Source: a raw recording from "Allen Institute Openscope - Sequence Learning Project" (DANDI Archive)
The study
Head-fixed mice on a running wheel passively watch three 2 s natural movie clips (A, B, C) while two-photon microscopy images four visual cortical areas at two depths each. Sessions in random order precede and follow training on the fixed order A-B-C. The study asks whether cortical neurons come to predict a learned sequence, and whether this is common to several areas.

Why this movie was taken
It is one of many recordings, not chosen for what it shows, from a random-order session with three earlier training sessions on record. Awake female mouse 688426, 153 days old, Cux2-CreERT2;Camk2a-tTA;Ai93(TITL-GCaMP6f); posteromedial visual cortex (PM), 259 µm deep, 23 min into the session. GCaMP6f in upper-layer excitatory neurons brightens when a cell fires. Left: fluorescence. Right: dF/F against each pixel's median in the clip, black 0% to white +78%; flickering speckle is noise. 142 frames over 59.32 s, about 0.42 s apart, each averaging 4 raw frames; motion-corrected, cropped, shrunk and smoothed; 1.17 µm per pixel. Onsets (s): C -1.2, grey 0.8, B 2.8, B 4.8, A 6.8, grey 8.8, A 10.8, C 12.8, B 14.8, grey 16.8-24.8, C 24.8, C 26.8, A 28.8, grey 30.8, C 32.8, grey 34.8, C 36.8, B 38.8, A 40.8, B 42.8, C 44.8, B 46.8, grey 48.8-52.8, B 52.8, B 54.8, grey 56.8, C 58.8. Running (cm/s, 3 s means): 13 0 0 0 1 0 1 16 39 22 37 53 51 1 27 35 51 38 38 33.

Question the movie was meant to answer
Which cells change in brightness, when, and does this bear any relation to the clips, the grey screen or running?

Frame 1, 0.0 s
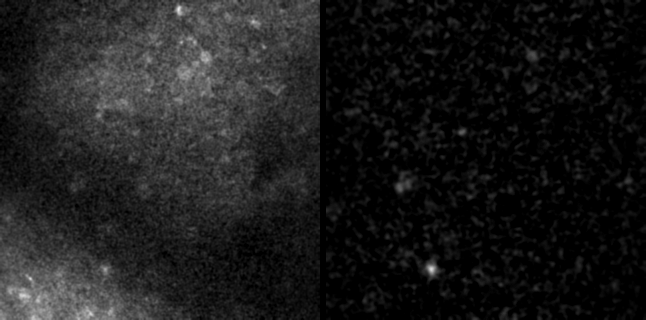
These are upper-layer excitatory neurons of PM, a higher visual area that receives input from primary visual cortex, embedded in the neuropil of dendrites and axons that gives the diffuse glow. When a neuron fires, calcium enters through voltage-gated channels and binds GCaMP6f. The brightening rises within tens to hundreds of milliseconds and fades over roughly a second, so each frame reports recent spiking. Some somata appear as rings, because the indicator is largely kept out of the nucleus. The dark band between the two brighter neuropil regions is probably the shadow of an overlying vessel, so cells there are dimmer for optical reasons.

The experiment asks whether such cells follow clip identity, expectation of the next clip, or running. Here the order is random, although the mouse has already had training sessions.

Clip C is 1.2 s in, and the mouse is running (13 cm/s averaged over the first 3 s). Activity is sparse: one neuron at the vessel-side edge of the corner neuropil is clearly elevated, a cell or close pair within the dark band is moderately so, and a small spot and a ring-shaped soma in the upper neuropil are only slightly up. The strongest cell could be responding to C, to running, or spontaneously; one frame cannot separate these.

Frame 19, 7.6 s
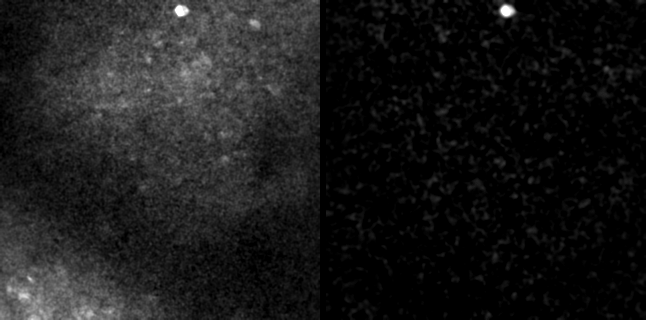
PM neurons take turns firing in brief, sparse bursts, and this continues after the mouse stops: running averages 0 cm/s from 3 to 9 s, so locomotion is not needed for the later events. The two strongest cells from clip C are back at baseline by 1.3 s, half a second into grey, as expected for a short calcium transient. During that grey, an upper-neuropil neuron and then several corner cells brighten, so a moving clip is not required for firing.

One neuron on the far side of the upper neuropil fires a separate burst in each B presentation: it peaks at 4.2 s, 1.4 s into the first, falls back by 5.0 s, and peaks again at 5.9 s, 1.1 s into the second. It is near baseline through the first 0.8 s of A. A repeat at a similar delay makes it a candidate B-responsive cell, pending later B's.

The neuron at the upper margin is now by far the most active, near or beyond the top of the scale from 7.2 s. It was weakly active from 5.5 s and already rising at 6.3 s, before A began at 6.8 s, so A's onset cannot have started this event, though A may have boosted it. Late-B drive or spontaneous bursting are alternatives.

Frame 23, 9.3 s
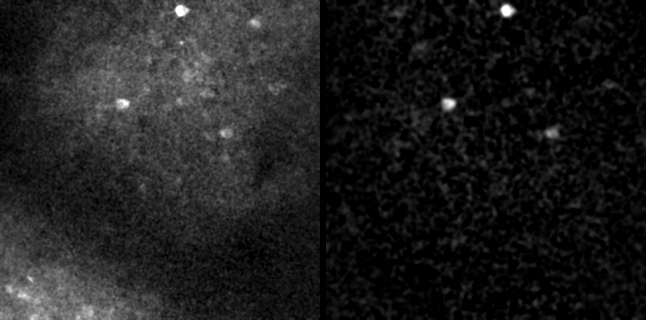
The upper-margin neuron probably keeps firing rather than coasting on one burst: it has stayed high since before A began and is still near or beyond the top of the scale 0.5 s into grey, about 3 s in all. GCaMP6f would normally fade sooner, although clipping could hide a partial decline.

Two other neurons in the upper neuropil join late in A. The one nearer the dark band's far end appears at 8.4 s, 1.6 s into A, peaks as A gives way to grey at 8.8 s, and is already fading at 9.3 s. This fits a brief burst driven by A's final scenes. The second neuron is barely up at 8.4 s, rises clearly at 8.8 s as grey begins, and is strongest at 9.3 s; the faint signal beside it at 8.0 s belongs to an adjacent cell, the one active in grey at 2.1 s. Its activity therefore builds mainly across the switch to grey. Late-A drive, an offset response or spontaneous firing could each explain it.

Running averages 0 cm/s throughout, so locomotion did not recruit them. The A starting at 10.8 s will test whether either response repeats.

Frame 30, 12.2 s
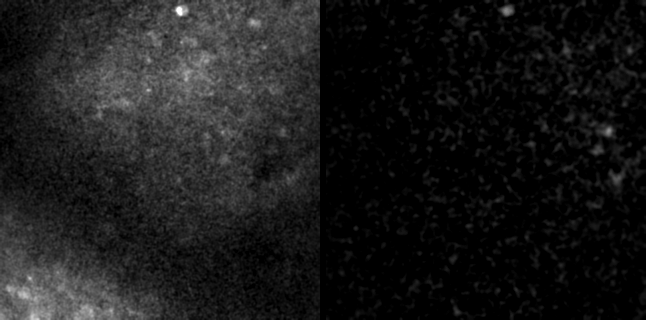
The upper-margin neuron fires a second burst, this time within clip A. Its first event outlasts A, staying at or near the top of the scale until 9.7 s, then declines through grey to a faint signal at 10.9 s. By 11.4 s, 0.6 s into the new A, it is bright again, and it fades by 12.2 s. This supports some A drive, although the first event began before A, so recurrent spontaneous bursting remains possible.

The neuron still growing at 9.3 s reaches its maximum at 9.7–10.1 s, well into grey, so its peak comes later than I could judge before. It is near baseline at 10.9 s and has not returned by 1.4 s into A, which favours an offset or spontaneous event over reliable A drive.

The cell nearer the dark band fades by 10.1 s and shows only weak signal during A; its late-A window is still to come. Faint patches beyond it at 12.2 s may be newly active cells or slight tissue movement. Running averages 0 cm/s up to 12 s.

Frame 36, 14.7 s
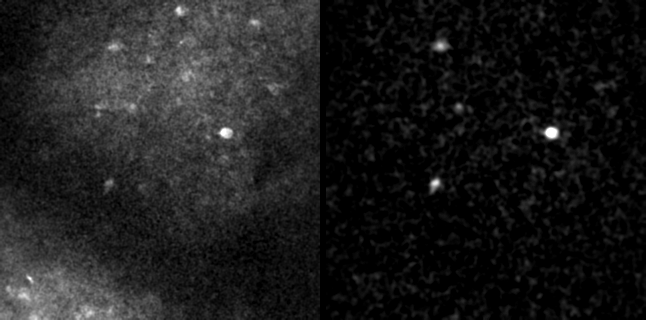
A neuron whose dendrite crosses the corner neuropil probably fires a strong burst around the A-to-C switch. Its elongated trunk brightens at 12.6 s, and finer branches, faint then, light up with it at 13.0 s. The trunk then fades until 14.3 s, as a calcium transient does. Back-propagating spikes or a dendritic spike could each produce this. The rise falls in the averaged frame next to C's onset at 12.8 s, so it cannot be placed before or after it. One of the faint patches at 12.2 s proves to be a real neuron, peaking late in A.

During C, a neuron in the dark band turns on at 13.9 s, 1.1 s into the clip, and stays active. It lies about 35 µm from the dark-band cell seen 1.2 s into the first C, so it is a different neuron, and neither has yet been seen in two C's. An upper-neuropil neuron joins at 14.3 s. At 14.7 s, near C's end, the neuron that fired late in the first A jumps to the top of the scale. It was only weakly active in the second A, so A selectivity is unlikely. Running averages only 1 cm/s.

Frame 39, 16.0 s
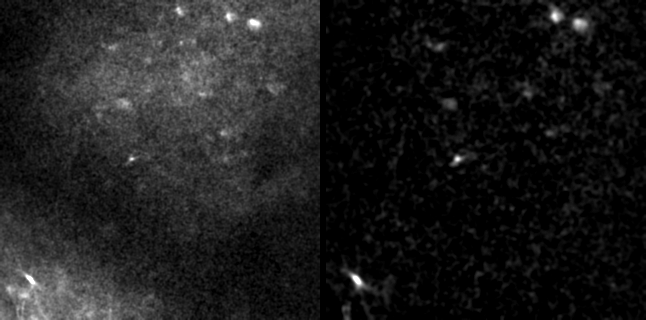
PM's active set turns over as C gives way to B at 14.8 s, while running stays at about 0 cm/s. The neuron at the top of the scale late in C is still bright 0.3 s into B but close to baseline by 15.6 s, as expected for calcium clearing after a brief burst. The dark-band cell also fades by 15.6 s, so its activity tracks C's second half and end. This neuron was not visibly active 1.2 s into the opening C, so one C response alone does not make it C-locked.

During B, a small, elongated structure beside the dark band appears abruptly at 15.6 s and is already weaker at 16.0 s; it may be a dendritic segment. Two neighbouring neurons at the upper margin are strong at 16.0 s: one was already modestly active at 15.1 s, whereas the other jumps within one frame.

The corner dendrite fires again at 16.0 s, trunk and fine branches together, 1.2 s into B. Its earlier event straddled A and C, so selectivity for one clip looks less likely; recurrent spontaneous bursting or shared visual features could explain both.

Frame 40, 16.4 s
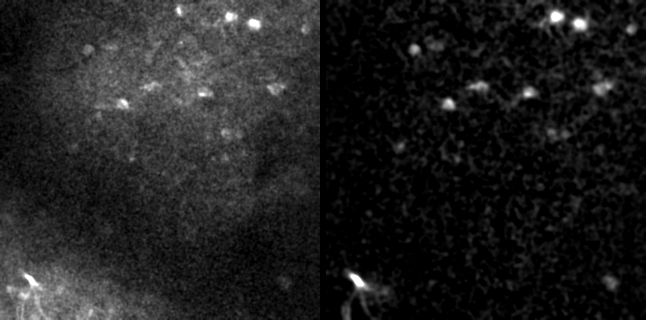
PM shifts from a few active cells to a loosely synchronous group, 1.6 s into B. Within one frame, several neurons scattered across the upper neuropil brighten together: two or three were near baseline at 16.0 s, while others were already faintly active and strengthen. A weaker cell also appears in the dark band. The upper-margin pair rises further, one cell catching up with the other, so both are probably still firing.

Shared drive from B's late scenes is one explanation; a spontaneous or arousal-linked population event is another. Running averages 0 cm/s, so locomotion is unlikely. A small focus shift could add to simultaneous changes, but the staggered rises favour real activity.

The corner dendrite stays strong and its branches become clearer, so calcium remains high across the arbor. The small structure beside the dark band is almost gone; thin processes generally clear calcium quickly, which fits a dendritic segment. Grey at 16.8 s will show whether the group outlasts the clip.

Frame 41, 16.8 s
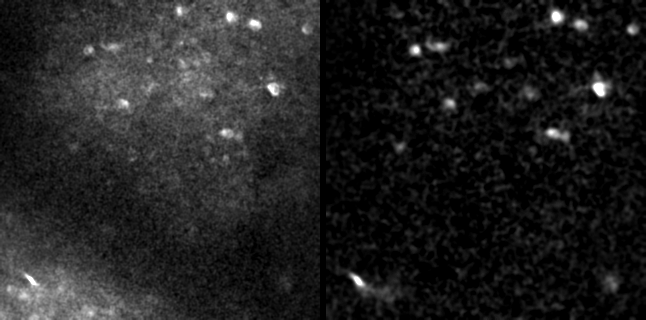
PM's group event is turning over rather than switching off together: within 0.4 s some neurons fade while others reach their strongest signal yet. The neuron on the far side of the upper neuropil goes from moderate to the top of the scale, so it probably fires a strong burst. It is the candidate that fired in the two earlier B's, so it has now been active in the later part of all three B's and in no A or C so far. An adjacent pair below it and an elongated cell nearer the upper margin also strengthen; the pair's brighter member is the cell that fired late in A and late in C, so it is not tied to one clip. Meanwhile three mid-neuropil cells dim, as does one of the upper-margin pair; its partner stays bright.

All the risers were already faintly active at 16.4 s, so grey onset at 16.8 s did not start this. Late-B scenes driving different cells in turn would fit, as would a spontaneous event, with running still averaging 0 cm/s.

The corner dendrite's fine branches fade strongly while its trunk stays bright, consistent with faster calcium clearance in thin processes, though clipping of the trunk or a slight focus shift could contribute.

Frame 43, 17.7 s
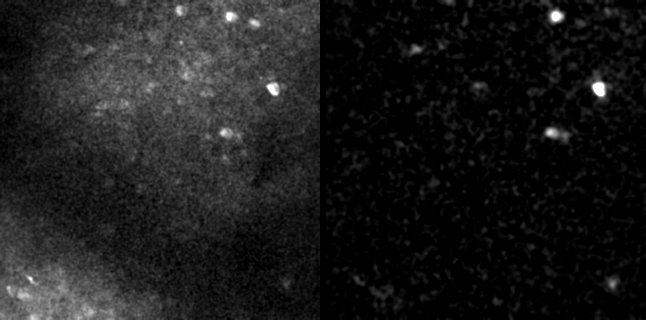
PM's group event largely collapses within 0.9 s of grey, but it does not end in all cells together. The mid-neuropil cells are mostly gone by 17.2 s, while the two neighbours near the upper margin, away from the bright pair, hold on until then and are weak by 17.7 s. This staggered loss fits calcium clearing from bursts that ended at different times during late B. The corner dendrite's trunk now also clears, falling sharply at 17.2 s and nearly to baseline at 17.7 s.

A few neurons outlast the clip. The far-side neuron and one of the upper-margin pair stay very bright, and the adjacent pair peaks at 17.2 s before easing, so it probably fired into early grey. A weak dark-band cell also persists. In the fluorescence the far-side neuron climbs until 17.2 s, to about 130% above its baseline, and only begins to fall at 17.7 s, so it too probably fires into early grey. Lingering responses to B's last scenes, an offset response or spontaneous firing could explain this. Running averages 0 cm/s, so locomotion does not explain their persistence.

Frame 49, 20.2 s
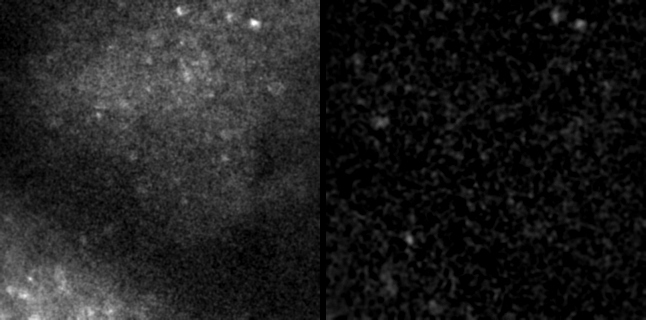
PM falls nearly silent in the grey screen: the last neurons from the late-B event run down, and none starts a strong new burst. The far-side neuron stops firing hard. Its fluorescence is down by about a third from its peak at 18.1 s, fades steadily to a faint ring by 19.4 s, and is barely detectable by 19.8 s. The bright upper-margin cell falls sooner, from 17.7 s to baseline by 18.9 s, and the weak dark-band cell is gone by 18.5 s.

The adjacent pair clears differently, holding a moderate level from 18.1 to 18.9 s and still visible at 19.4 s. A plateau that long after the clip means a few further spikes into grey are likely.

Almost nothing is active at 19.8 s, 3 s after the clip. Quiet with visual drive removed is compatible with a clip contribution and weakens a broad grey-offset response, although a spontaneous event could also simply have ended. By 20.2 s, both upper-margin neighbours and a few other spots brighten weakly, perhaps sparse spontaneous firing. Running averages just 1 cm/s from 18 to 21 s.

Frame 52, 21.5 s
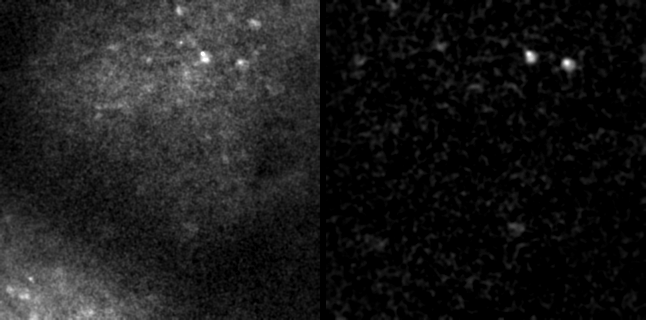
PM's near-silence in grey gives way to isolated bursts from a few neurons, 3.8 to 4.7 s after the last clip ended, so the screen's offset or a lingering visual response is an unlikely trigger. One upper-neuropil neuron starts at 20.6 s, is much stronger by 21.0 s and remains high at 21.5 s. A second neuron nearby is at baseline at 21.0 s but strong by 21.5 s, so the two start separately rather than in one synchronous event. A weaker cell at the dark band's edge also appears at 21.0 s and persists.

The upper-margin neighbours' weak rise at 20.2 s is gone by 20.6 s, so it came to no more than a few spikes, if any.

Spontaneous firing is the simplest explanation. Running averages 1 cm/s up to 21 s but 16 cm/s over 21–24 s, so rising arousal before or at running onset could contribute; 3 s means cannot place that onset.

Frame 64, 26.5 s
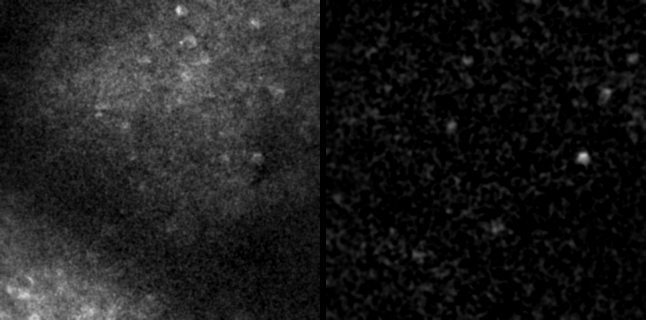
PM stays sparse as running picks up (16 cm/s over 21–24 s, 39 over 24–27 s), so locomotion brings no broad increase in firing here. The two neurons strong at 21.5 s are near baseline by 22.3 s, consistent with brief bursts.

The upper-margin neuron that was active around the two A's then fires hard again, at the top of the scale from 22.3 to 23.6 s, moderate at 24.0 s and near baseline by 24.8 s. It starts about 5 s into grey, so no clip drives it, which favours recurrent spontaneous bursting or a running or arousal effect over A selectivity. A neuron near the far margin fires at 23.6 s; it is the one that peaked late in A at 12.6 s, and here it needs no clip either.

A few weaker cells appear at 24.0 s; one, visible through 25.7 s, predates clip C at 24.8 s. During C, a far-margin neuron is up at 25.7 s, and by 26.5 s, 1.7 s in, another is strong while several brighten weakly. These may be late-C responses. The faint dark-band spots at 26.5 s are not at the site of either earlier dark-band cell, so neither repeats in this C.

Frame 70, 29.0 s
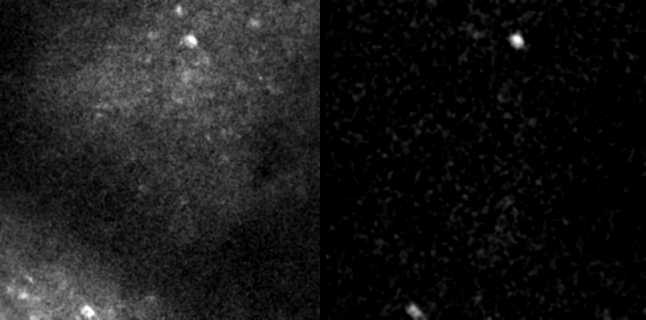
PM activity again narrows to a few neurons as C repeats at 26.8 s. The late-C cells fade, the strongest dropping sharply by 26.9 s. An upper-neuropil soma jumps near the top of the scale at 26.9 s. Late drive from the first C, spontaneous firing or a fast response to the repeat are all possible, because each frame averages 0.4 s. It dims at 27.8 s, then recovers by 28.2 s and stays bright to 29.0 s, so it probably fires again during C rather than coasting on one calcium transient.

A small elongated structure bordering the upper neuropil appears abruptly at 27.8 s and is gone by 29.0 s. It resembles the one seen during B but lies about 100 µm away, so it is another cell or process and says nothing about that one's selectivity.

The dark-band neuron from the C at 12.8 s is silent in this C too, which further weakens it as a C candidate. A corner neuron appears at 29.0 s, only 0.2 s into A, so its drive may predate A. Running averages 22 cm/s over 27–30 s without broad recruitment.

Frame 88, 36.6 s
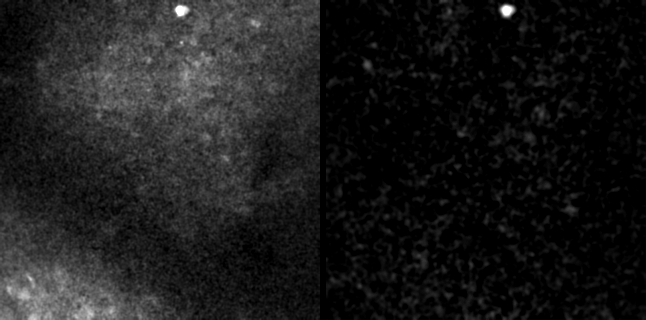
PM stays sparse during fast running (37 cm/s over 30–33 s, 53 over 33–36 s), further evidence against broad recruitment by locomotion. The upper-neuropil soma is silent by 30.3 s and the corner neuron is fading, so neither is strongly active late in A.

At 31.6 s, 0.8 s into grey, an obliquely running process near the dark band brightens, with a diffuse halo that suggests a dendrite and its out-of-focus branches. A far-margin neuron and several weaker cells are also up, and nearly all are quiet by 32.8 s. Offset, lingering late-A or spontaneous activity could explain this. One upper-neuropil cell is weak during A and in grey, then stronger at 34.1 s, 1.3 s into C, so clip selectivity is unlikely.

The upper-margin neuron is quiet at 34.1 s, rises at 34.5 s, 1.7 s into C, and stays at the top of the scale from 34.9 to 36.6 s, through grey. At 34.9 s fine processes radiating from it light up as well, so calcium enters its dendrites during this strong burst, probably by back-propagating spikes. Grey onset cannot have started it, though late-C drive could. Its silence at 29.0 and 30.3 s weakens its A candidacy and favours recurrent spontaneous bursting.

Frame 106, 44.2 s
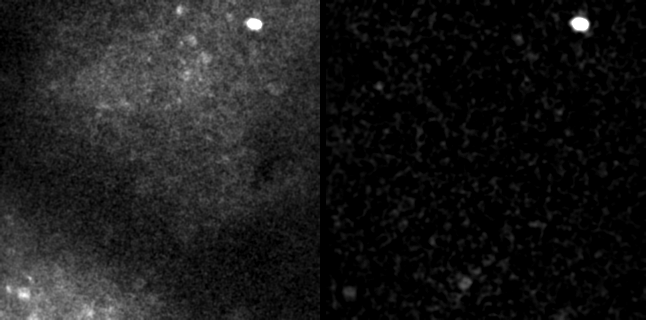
PM stays sparse, with different neurons taking turns as running falls from 51 cm/s (36–39 s) to 1 (39–42 s) and then recovers to 27, so activity again does not scale with speed. The upper-margin neuron's burst ends, leaving only weak signal 1.1 s into C. A neuron bordering the dark band is active then, but not at the site of either earlier dark-band cell, so it does not revive a C candidate.

Several scattered cells are modestly up 0.3 s into B, too early to exclude late-C drive, and are gone by 40.4 s. A far-margin neuron, active late in B, persists 0.9 s into A, when three others have joined. One of these, near the upper margin, peaks at 42.1–42.5 s late in A, though it was silent in earlier A's; another is the corner cell from the opening C, so C is not required for it.

Two upper-neuropil neurons are bright 0.1 s into the next B. The soma active across C and A at 26.9–29.4 s was already rising at 42.5 s, so B did not start it, and it is nearly silent by 44.2 s. The other, one of the upper-margin pair active late in B at 16.0 s, jumps from baseline within that frame and stays at the top of the scale from 43.3 s, with fine processes lit around its soma, a strong burst that B's onset could have driven. The far-side B candidate is silent in both B's.

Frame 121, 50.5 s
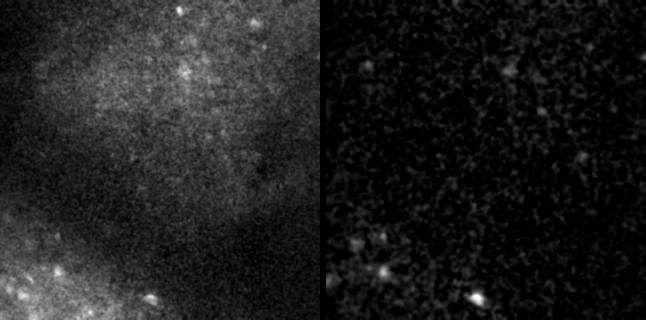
PM neurons keep bursting in turn through C, B and grey. The neuron of the upper-margin pair that topped the scale in the last B dims through C to a faint signal 0.3 s into the next B. By 0.7 s in it is back at the top of the scale, so it fires a new burst, which is fading by 1.6 s and near baseline by 0.8 s into grey. Its bursts in successive B's start early, within about half a second and 0.7 s of onset, whereas at 16.0 s it fired 1.2 s in. It is therefore a B candidate with no fixed delay, and it did not respond in every B. It is not the upper-margin neuron that fired in grey.

A neuron at the field's upper edge rises by 45.0 s, is at the top of the scale until 45.9 s, 1.1 s into C, and has mostly faded by 46.7 s; C onset or late B could have driven it. A mid-neuropil neuron, the one that peaked in grey at 9.7–10.1 s, is already rising in late C and up 0.3 s into B, so B's onset did not start it.

A neuron at the far edge fires 0.4 s into grey. PM is nearly silent at 49.6 s, yet by 50.5 s, 1.7 s into grey, a vessel-side neuron fires strongly and a few corner cells join. Spontaneous firing is simplest; running averages 51 cm/s, so arousal could contribute.

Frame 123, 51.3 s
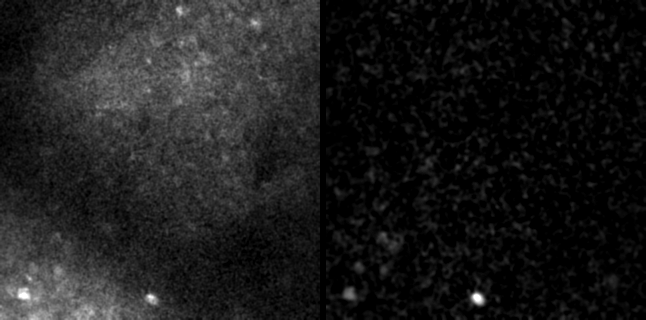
One PM neuron dominates an otherwise quiet grey screen. The vessel-side neuron strengthens to a peak at 50.9 s, with fluorescence about 125% above its baseline, 2.1 s after the last clip ended. At 51.3 s it still tops the activity scale, but its fluorescence has already fallen by over a quarter, so its main burst ended around 50.9 s and its calcium is clearing, perhaps with a few more spikes. It is not the strongest cell of the opening C, which lies about 60 µm away, and it was not clearly active before. A burst this late in grey favours spontaneous or running-related firing.

The corner neurons do not follow it. The clearest one at 50.5 s fades steadily to weak signal by 51.3 s, as calcium clears after a brief burst. Another nearby, which also fired as B ended at 48.8 s, becomes modestly active only at 51.3 s. The weak upper-neuropil spots are also gone. With running at 51 cm/s and then 38, arousal could excite individual cells, but it again fails to recruit the population.

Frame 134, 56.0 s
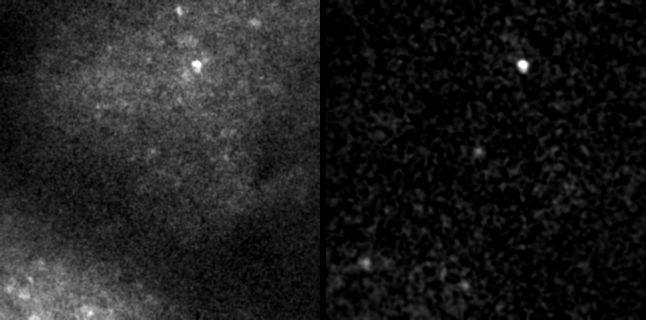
PM neurons take over from one another across the grey-to-B transition, and one begins a sustained burst late in the first B. The vessel-side neuron's burst ends: its signal falls by 52.2 s and is gone by 53.4 s. By 52.2 s two upper-neuropil neurons are bright, still in grey, so B cannot have started them. The one nearer the upper margin, the soma that earlier fired across C and A, fades quickly, whereas the other, which fired during C at 34.1 s, stays strong to 53.4 s and weakens until 54.3 s, suggesting a longer spike train with no clear boost from B.

A corner neuron is up 0.2 s into B but not 0.3 s into the next, so a reliable onset response is unlikely.

Another upper-neuropil neuron is faint at 54.3 s, 1.5 s into B, strong by 54.7 s and near the top of the scale from 55.1 to 56.0 s. It probably keeps spiking into the second B; late-B drive or spontaneous bursting could start it. It also fired briefly early in C, at 33.2 s, so B is not required. A weak mid-neuropil cell joins at 56.0 s. The far-side candidate from the first three B's is silent again. Running averages 38 cm/s throughout, so steady locomotion does not explain these turnovers.

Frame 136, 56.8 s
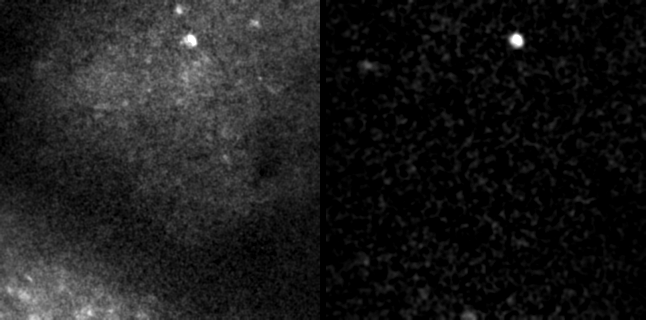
Firing passes from one upper-neuropil neuron to another late in the second B. The neuron that had topped the scale since 55.1 s drops to moderate by 56.4 s and to baseline by 56.8 s, so it probably stopped spiking around 56.0 s and its calcium cleared. A neighbour nearer the upper margin goes from baseline at 56.0 s to the top of the scale at 56.4 s, 1.6 s into B, and is still there at 56.8 s. Both are visible together at 56.4 s, so this is two cells rather than one displaced by tissue movement.

The riser started before grey, so grey did not trigger it. It is the soma that burst across C and A at 26.9–29.4 s, just before B at 42.5 s, and in grey at 52.2 s, so it has now fired with every kind of screen. Recurrent bursting of its own fits better than drive by late B. It is not the upper-margin cell that fired in three earlier B's, which stays silent in both of these. The mid-neuropil cell is gone by 56.8 s. Running averages 38 cm/s without wider recruitment.

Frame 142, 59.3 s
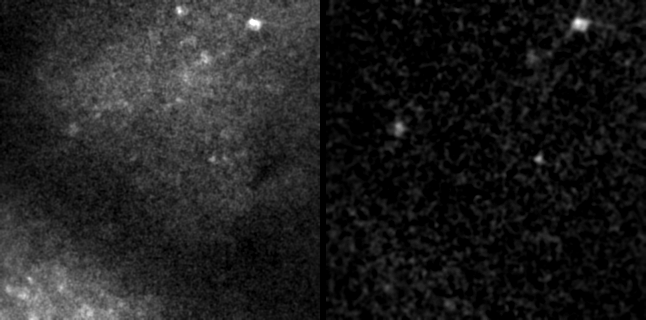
PM neurons keep handing off brief bursts through grey and into C. The upper-neuropil soma's late-B burst outlasts the clip by at least 0.4 s, then falls to modest signal by 57.6 s. An adjacent neuron, one of the two that fired in grey at 21.5 s, goes from baseline at 56.8 s to strong at 57.2 s and tops the scale at 57.6 s before clearing. Lingering late-B drive, an offset response or spontaneous firing could explain it, as for the weaker cells toward the far margin at 57.2 s.

A ring-shaped soma bordering the dark band is faint at 58.1 s and at the top of the scale by 58.5 s. It precedes C, so C cannot have triggered it, and it fades during the clip as calcium clears.

One of the upper-margin pair jumps from baseline at 58.9 s to strong at 59.3 s, 0.5 s into C, with faint process-like signal around it. It is the neuron that fired in three B's (16.0, 42.9 and 47.5 s), so it is not strictly B-selective. It showed no strong onset burst in earlier C's, and it is not the upper-edge cell active 0.6 s into one of them, so a C-onset response gains no support. Running averages 33 cm/s, again without broad recruitment.

